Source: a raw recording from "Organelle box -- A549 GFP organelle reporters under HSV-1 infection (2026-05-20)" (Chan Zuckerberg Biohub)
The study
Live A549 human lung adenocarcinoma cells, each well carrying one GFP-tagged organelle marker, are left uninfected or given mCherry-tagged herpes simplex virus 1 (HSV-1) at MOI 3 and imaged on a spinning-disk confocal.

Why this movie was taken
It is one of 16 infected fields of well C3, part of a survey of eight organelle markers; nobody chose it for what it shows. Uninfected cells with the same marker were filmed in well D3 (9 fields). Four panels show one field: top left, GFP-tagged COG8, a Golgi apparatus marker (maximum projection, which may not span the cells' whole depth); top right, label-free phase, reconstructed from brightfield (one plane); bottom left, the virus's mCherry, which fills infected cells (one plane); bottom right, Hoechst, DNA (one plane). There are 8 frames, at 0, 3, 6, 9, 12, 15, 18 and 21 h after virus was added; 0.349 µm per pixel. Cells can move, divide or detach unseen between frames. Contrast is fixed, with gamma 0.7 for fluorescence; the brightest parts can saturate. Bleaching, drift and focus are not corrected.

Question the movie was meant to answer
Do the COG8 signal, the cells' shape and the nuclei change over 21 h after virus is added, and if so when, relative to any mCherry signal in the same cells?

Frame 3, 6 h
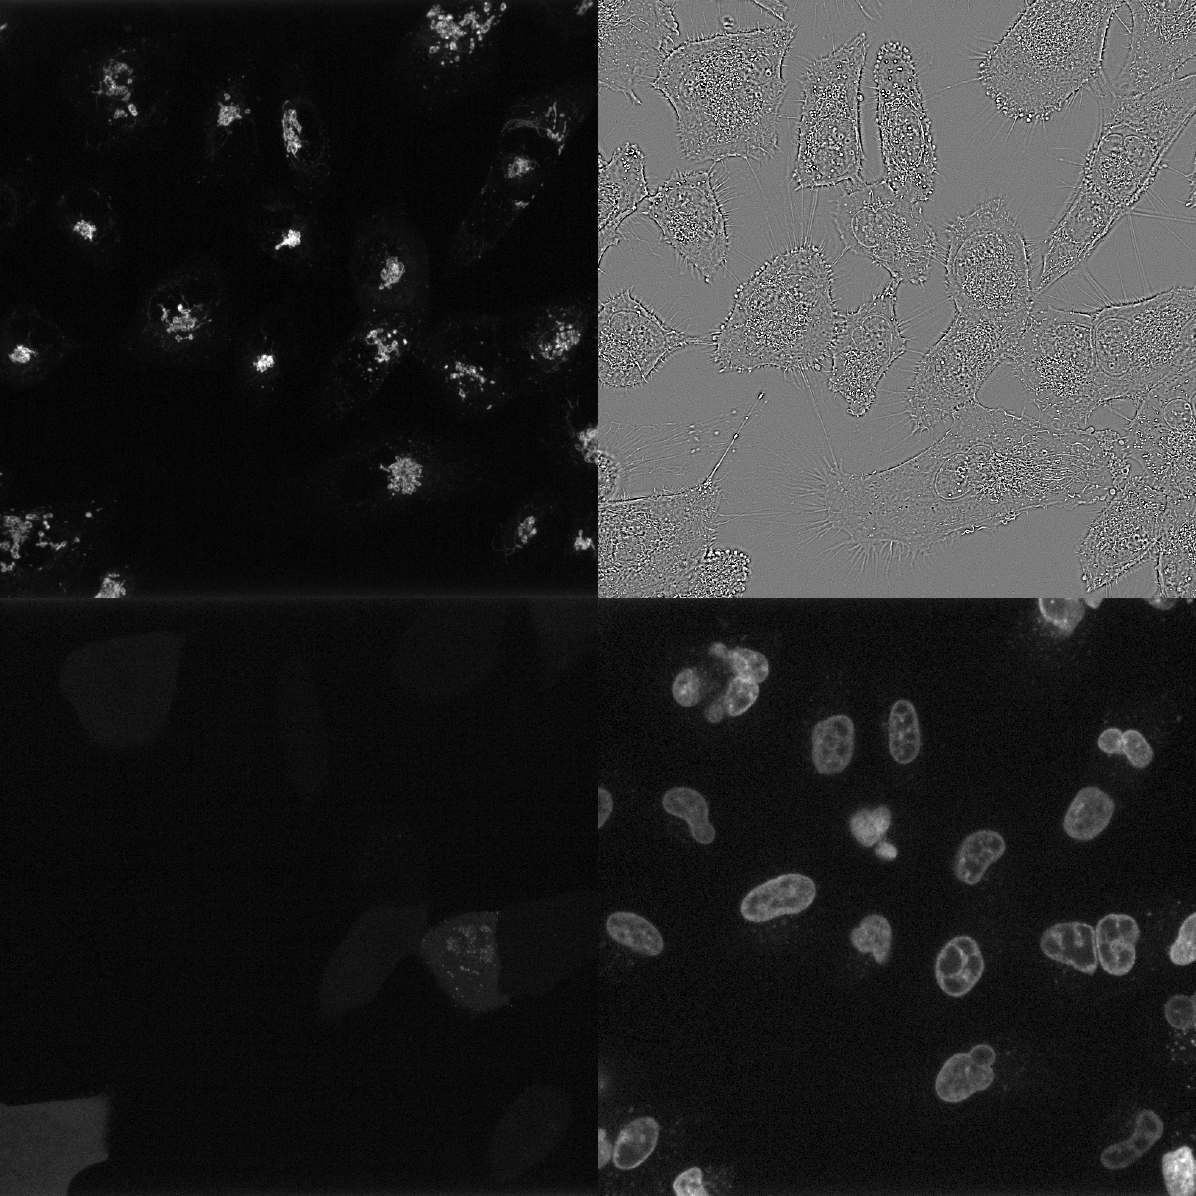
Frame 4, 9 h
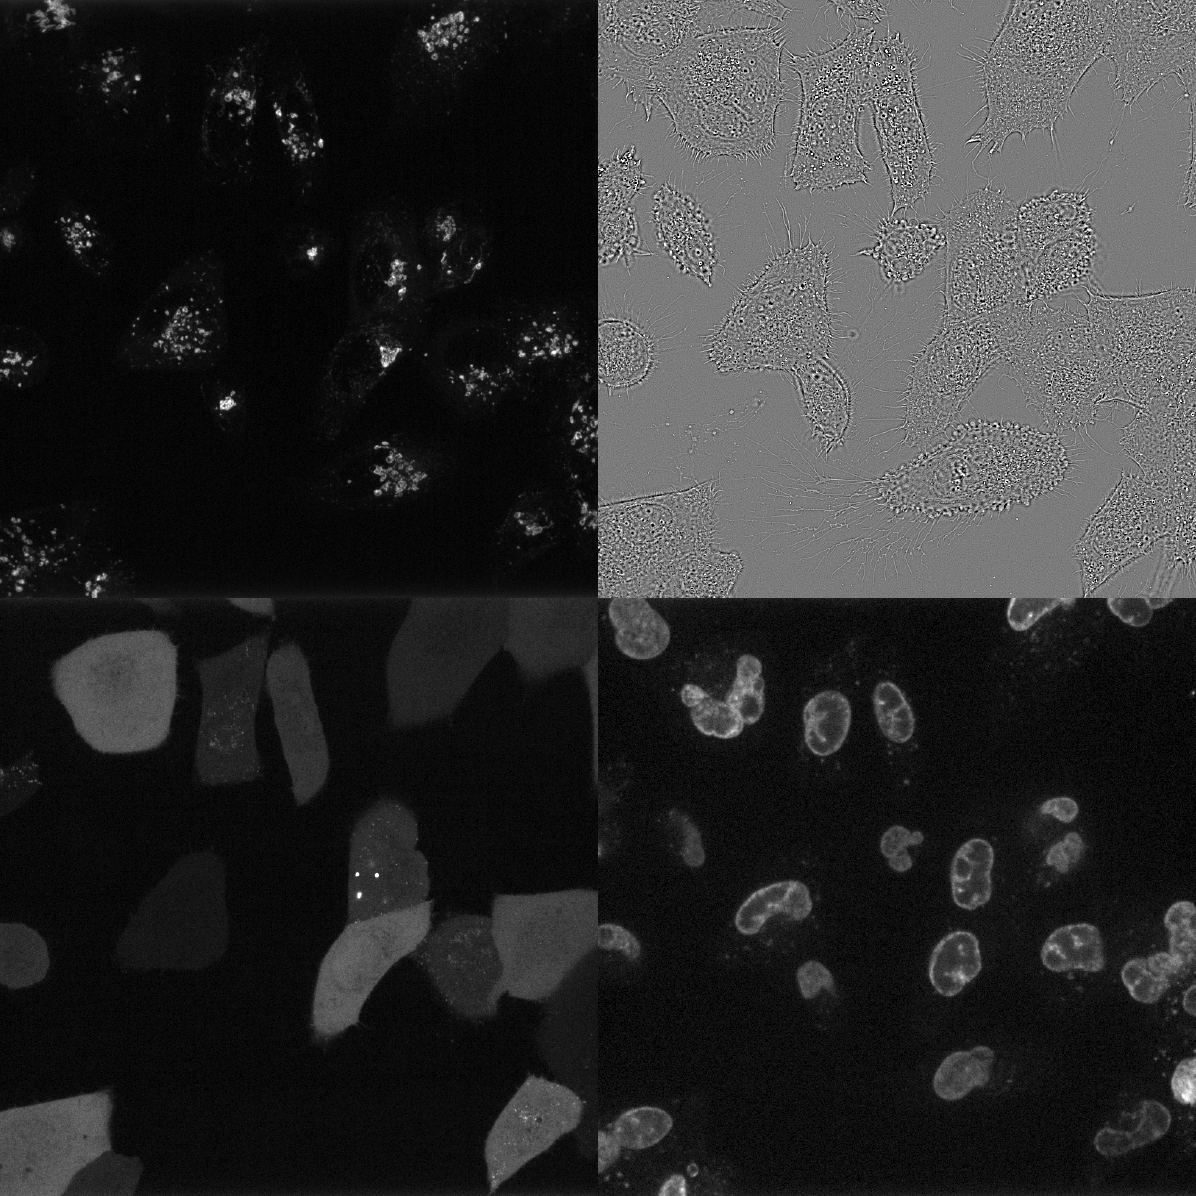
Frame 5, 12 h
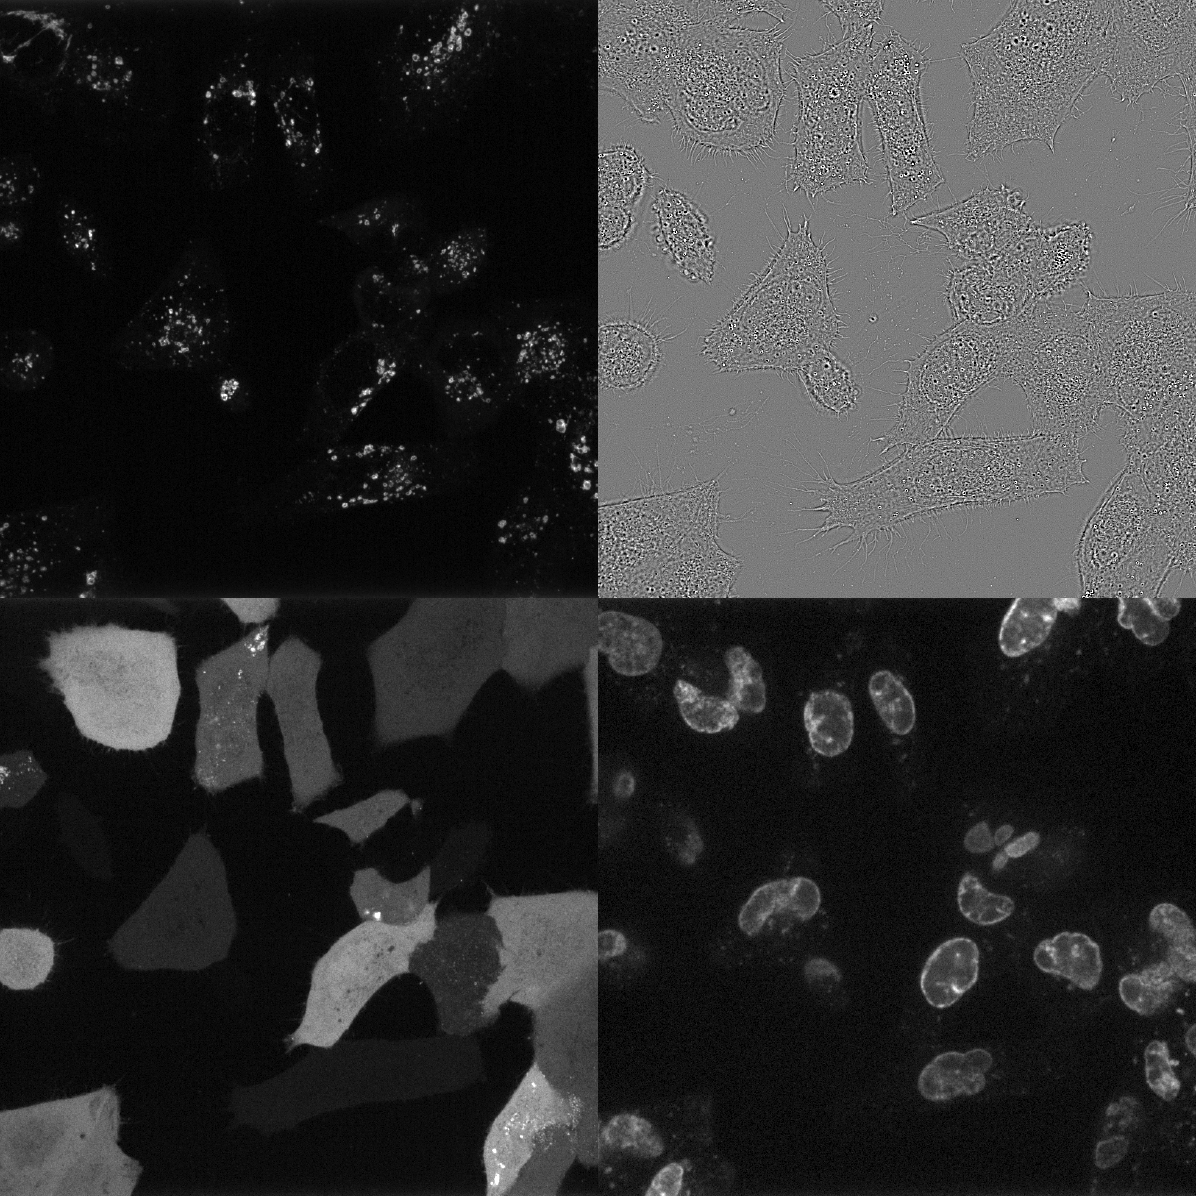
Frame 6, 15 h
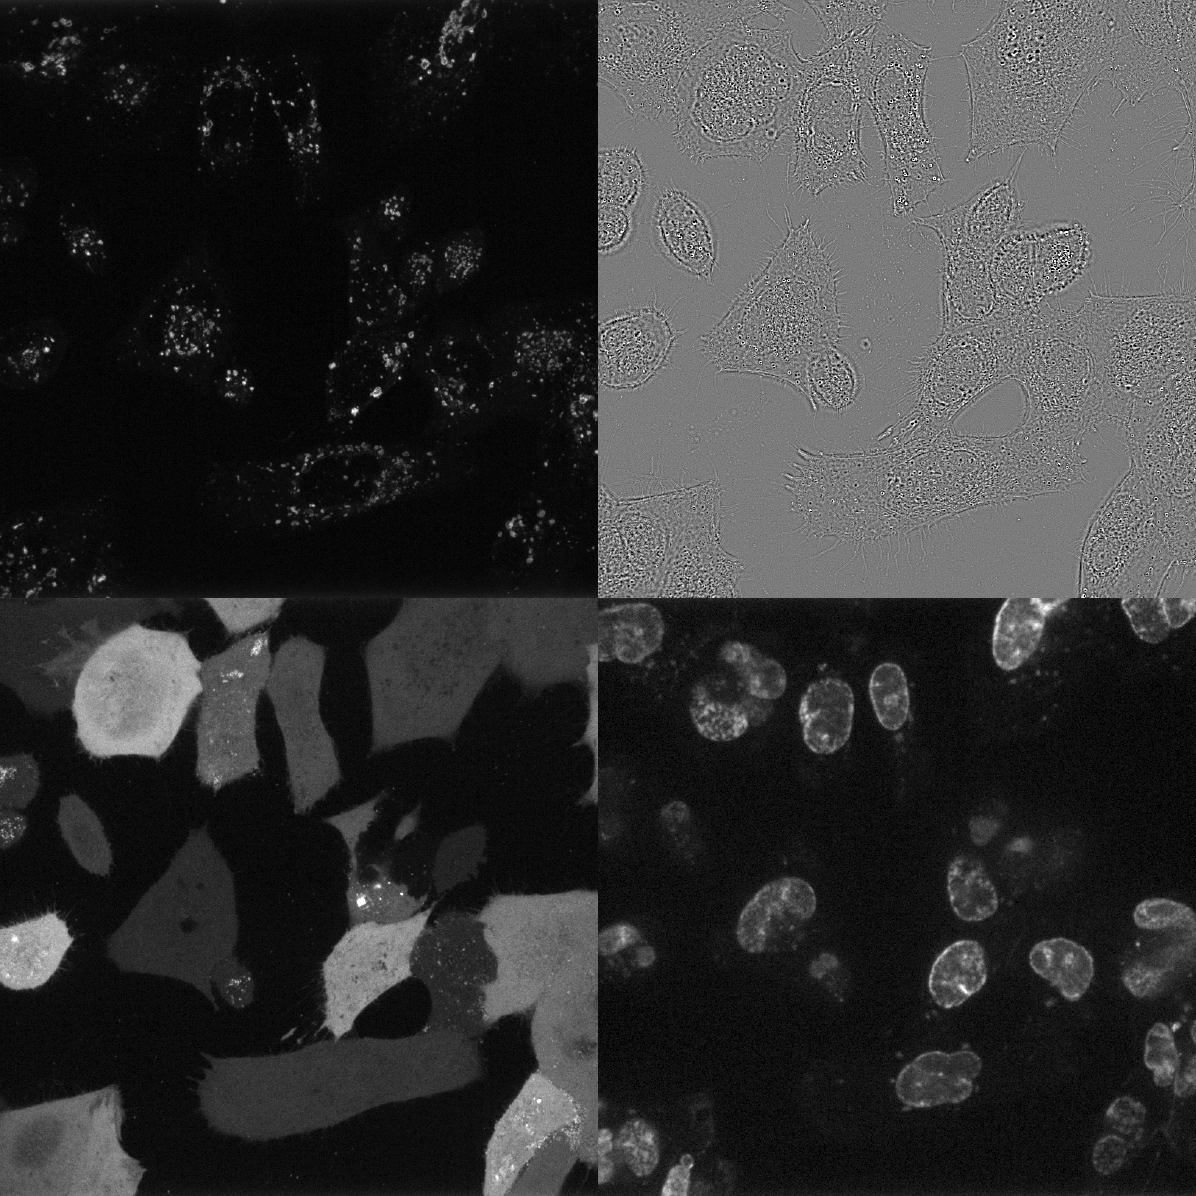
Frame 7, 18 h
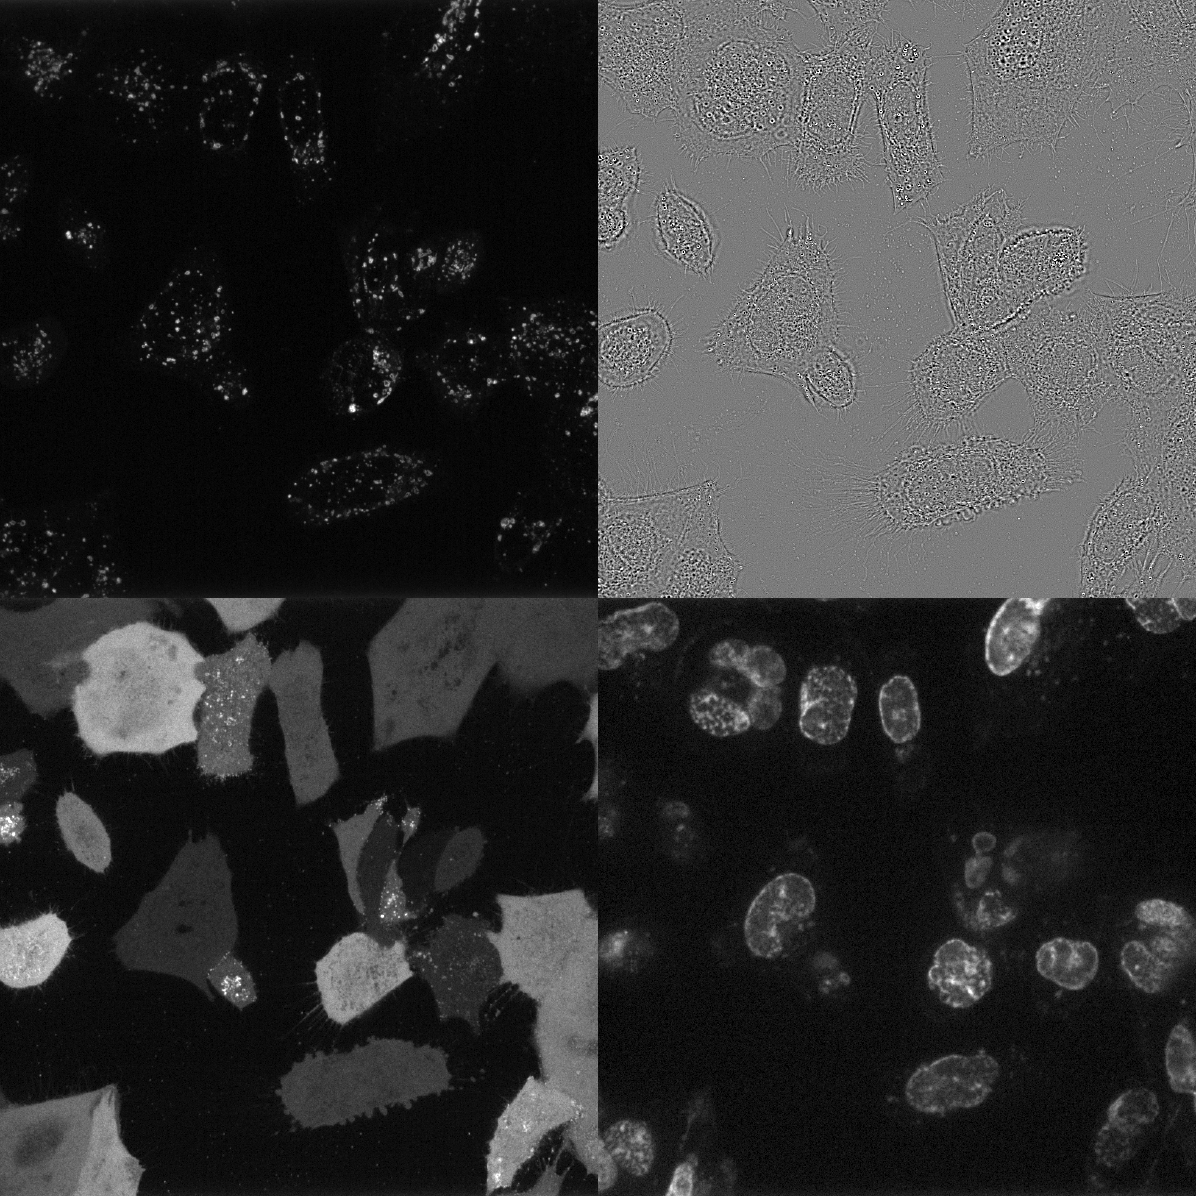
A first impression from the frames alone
Golgi dispersal and detectable viral reporter occur in opposite orders in different cells. Seen: the large lower cell's COG8 cluster opens into separate bodies at 9 h with no detectable mCherry, which appears at 12 h. The corner cell and the small cell have traces of mCherry at 12 h with a long strand or tight cluster that is lost only by 15 h. Inference: dispersal may be triggered by something other than cumulative reporter expression, such as immediate-early proteins, cytoskeletal change, or signals from infected neighbours.

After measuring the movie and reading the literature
Golgi scattering and virus signal come either way round
In herpes-infected lung cells filmed every three hours, the Golgi usually scatters with or after the virus's red signal, but one cell clearly scattered a frame before it and a few others seem to, though early scattering was no commoner than in uninfected cells.

Herpes simplex virus is known to break up the Golgi. The question is whether the viral mCherry signal predicts when.

The reversal reported is there, in 1 cell against 1, with the third a near tie. In the large lower cell COG8 opens from one cluster at 6 h (largest piece 0.99) to 12 ring-like bodies at 9 h (0.22), while mCherry equals empty ground (+0.30±0.22 against +0.06±0.23) and reaches +22 only at 12 h. The corner cell does the opposite: mCherry is +6 to +8.5 at 12 h with a drop at its own edge while COG8 is in strands; rings come at 15 h. The small cell has a faint outline at 12 h (+4.1 against 0.8-1.9), but its tight cluster is already made of rings.

Across four infected fields of one well, dispersal with or after mCherry is the rule: 25 after, 12 same interval, 4 before of 41 roughly linked cells, one of the 4 rejected on viewing. The number before rises from 3/40 to 9/41 as the mCherry threshold rises, so detection limit matters. Dispersal follows infection overall: at 9 h 30/67 mCherry-positive cells against 6/58 controls.

The main result against a broad claim is that mCherry-negative cells in infected fields are not scattered more often than uninfected cells: 3/25 against 6/58 automatically, 4/25 against 3/25 in a shuffled sheet, imperfectly blind. Persistent new openings, 1/39 to 2/70 against 0/83 to 0/117, are too few to decide. So some early openings may be ordinary variation. A nuclear rim measure also gave no sign of hidden earlier infection, and onset times of the two events were uncorrelated.

The best reading is that both events are noisy readouts of each cell's infection, with normal variation added. The cause of early opening is untested. Immediate-early proteins, tegument or early cytoskeletal change remain possible: the large cell is retracted and blebbing at 9 h, yet the small cell is narrow then with a tight Golgi. No neighbour effect was seen, but only a large one is excluded. Projection or saturation could shift the small cell's call, but hardly the large cell's spread over four frames.

Published work places fragmentation after late-gene expression (PMC7948757) but shows trans-Golgi membranes both clustered and dispersed before strong late reporter (PMC9262197), and reporter onset spread over 3 h (PMC5671993). What remains new is same-cell live order in A549 with COG8, in a handful of cells.

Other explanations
1. Reporter lag or detection limit (about 45% that it contributes; about 15% alone). For: before-calls rise from 3/40 to 9/41 as the threshold rises; no immediate-early reporter. Against: a single fixed lag does not explain the corner and multinucleated cells unless dispersal also varies.
2. Ordinary Golgi variation unrelated to infection explains some early openings (about 35% that it contributes). For: 3/25 controls scattered against 4/25 mCherry-negative infected cells. Against: the large cell went from compact to open and kept spreading in every later frame, and 0 of 83-117 control transitions were new and persistent.
3. Shape or cytoskeletal change opens the Golgi (about 20% as main cause of early cases). For: the large cell is retracted and blebbing at 9 h. Against: the small cell is narrow at 9 h with a tight Golgi; retraction may itself come from infection. Untested.
4. Signal from infected neighbours (about 5%). Against: no excess in mCherry-negative cells: 3/65 against 4/48 at 6 h, 3/25 against 6/58 at 9 h. Only a large effect is excluded.
5. Artefact of projection, saturation or cell misassignment for the named cells (about 5-10%); see observation details.

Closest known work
Nearest: PMC9262197 (opened), HSV-1 with eYFP-ICP0 and gC-mCherry in U2OS. GM130 is clustered in early cells (ICP0 present, no high gC-mCherry) and dispersed late; its Fig 7A caption says TGN46 membranes were both clustered and dispersed at early stages, which suggests dispersal before a late mCherry reporter. Microtubule organising centres are already less pronounced early. Differs: fixed cells, not the same cell over time, not COG8 or A549.
PMC7948757 (opened): same virus design in human fibroblasts. Golgi compacts in stages 1-3, then fragments in all 12 stage 4 cells, after gC-mCherry; strong cell-to-cell heterogeneity. No reversed order in the passages read.
PMC5572415 (opened): HSV-1 fragments the Golgi in over 60% of infected neurons at 8 h, only in ICP8-positive cells; Src/dynamin 2 proposed. No per-cell order. It cites Campadelli 1993 (not opened).
PMC5671993 (opened): onset of an mCherry reporter differs by more than 3 h between cells at MOI 5. No Golgi.
PMC10901367, PMC7411930: seen in search only.
What is left as new: both orders in live single A549 cells with COG8, in a handful of cells.

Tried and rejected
Corner box mean: contaminated by neighbour glow; replaced by a row profile. Nuclear rim index: early-dispersed cells (0.26-0.45) did not exceed mCherry-negative compact cells or controls, so no evidence of hidden earlier infection; noisy. Field_C_3_13 (240,434), 6 h: a normal ribbon ring cut up by the threshold, rejected. Field_C_3_7 (199,123), 6 h: already has a faint mCherry outline, rejected. Shuffled sheet at 9 h: no clear excess in mCherry-negative cells (4/25 against 3/25); the automated measure missed some cells I scored by eye, e.g. field_C_3_3 (269,526) with 4 pieces. Automated linking is error-prone; used for rough proportions only. First segmentation script failed.

